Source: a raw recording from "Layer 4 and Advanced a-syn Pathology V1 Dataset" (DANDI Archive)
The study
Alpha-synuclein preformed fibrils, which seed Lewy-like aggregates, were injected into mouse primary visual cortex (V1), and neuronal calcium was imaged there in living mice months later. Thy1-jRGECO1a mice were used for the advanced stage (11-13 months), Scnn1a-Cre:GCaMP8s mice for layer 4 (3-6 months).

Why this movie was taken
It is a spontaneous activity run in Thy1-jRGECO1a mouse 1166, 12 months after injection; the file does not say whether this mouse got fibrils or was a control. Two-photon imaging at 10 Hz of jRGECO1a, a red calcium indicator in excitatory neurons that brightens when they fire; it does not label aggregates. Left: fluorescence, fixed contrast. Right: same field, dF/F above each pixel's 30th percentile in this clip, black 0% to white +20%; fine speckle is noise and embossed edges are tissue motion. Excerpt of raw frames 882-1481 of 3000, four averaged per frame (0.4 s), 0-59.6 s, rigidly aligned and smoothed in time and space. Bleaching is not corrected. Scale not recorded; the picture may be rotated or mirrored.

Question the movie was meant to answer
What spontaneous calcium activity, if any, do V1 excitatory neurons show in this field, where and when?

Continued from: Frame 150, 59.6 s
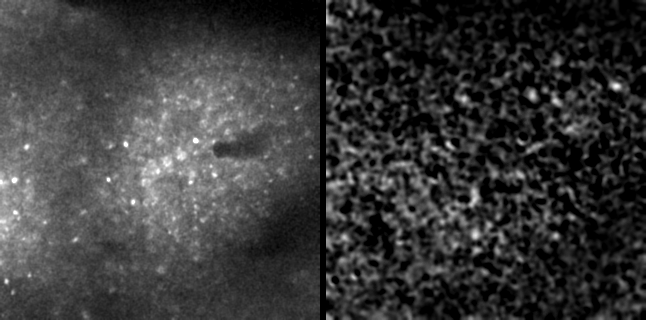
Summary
In V1, excitatory neurons fire without a stimulus, driven by recurrent and thalamic input and brain state. Spikes admit calcium, jRGECO1a brightens, and the signal fades as calcium is cleared, with a half-decay of about 0.1-0.2 s in these mouse lines [PMC6181368].

Here a neuron in the main soma group bursts strongly at 2.8-3.6 s. Probable brief transients follow beyond the vessel and in the dimmer neuropil, peaking near 3.6 s. A cell at the edge of the soma group bursts at 9.6 s and probably again at 12.8-13.6 s beside an active neighbour. Two cells in the opposite neuropil fire at 14.4-15.2 s, and one of them repeats at 16.8 s and 18.0-19.2 s. A cell beyond the vessel is probably active at 9.6-11.2 s, weakly at 42.0 s, and strongly at 56.4-57.6 s, brightening again at the end. Weaker probable bursts occur below the vessel at 23.2-23.6 s and in the opposite neuropil at 44.8-45.2 s and 48.4-49.2 s.

The neuropil rises and falls over about one to several seconds throughout, including 6.0 s, 14.8 s, 26.0 s, 30.4 s and 45.2 s. The tissue is displaced early on and slips slightly at about 6 s and 18 s, but most neuropil changes occur while it is nearly still.

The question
The movie largely answers it for somata. Sparse, mostly asynchronous bursts occur in scattered neurons. They are densest in the first 16 s but continue to the end, and several places brighten more than once. The best evidence is at 2.8-4.0 s and 56.4-58.0 s, then 3.6 s, 9.2-10.0 s, 14.4-15.2 s and 18.0-19.2 s, where compact signals rise and decay in place. Smoothing spreads even one 0.4 s event over about 1.2 s, so the firing was often briefer than it looks. The fall in neuropil signal of a few percent through the clip, from bleaching or waning activity, makes the early part look busier in dF/F.

No population-wide somatic burst appears. The neuropil waves are probably neural: the fixed bright points do not brighten or dim with them after the first two seconds, the two neuropil regions sometimes rise separately, and most rises come without sideways movement. One plane without a calcium-insensitive reference still cannot exclude axial motion. Nothing here shows an effect of alpha-synuclein, since this mouse's treatment is unknown.

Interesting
1. Firing recurs in the same places: the opposite neuropil at 14.8, 16.8 and 18.4 s, beyond the vessel at 10.0 and 57.2 s, and probably the soma-group edge at 9.6 and 12.8 s. Neighbours also overlap at 13.2-13.6 s and 14.8 s. A few readily active cells may share input, but confidence in that is low with only two pairs. Event rates and pairwise correlations across all 3000 frames, against time-shifted controls and by distance, would test it.

2. The neuropil waxes and wanes repeatedly without matching somatic bursts. In other work, V1 neuropil signals are coherent over at least 200 micrometres while individual cells share little of that signal [PMC5519560], so shared synaptic or long-range input is plausible; confidence is moderate. Simultaneous imaging of a static fluorophore, with pupil and locomotion tracking, would test this, and fast volumetric imaging would measure axial shifts.

3. Sharp bright points persist throughout with no convincing transients. In other work, unresponsive jRGECO1a accumulates in lysosomes, including in Thy1 lines [PMC4846379, PMC6181368]; age-related lipofuscin is an alternative. I am fairly confident that they do not report firing, but not of their identity. Emission spectra or lifetime imaging, then histology for LAMP1, lipofuscin and phosphorylated alpha-synuclein at the same sites, would identify them and test any link with pathology.

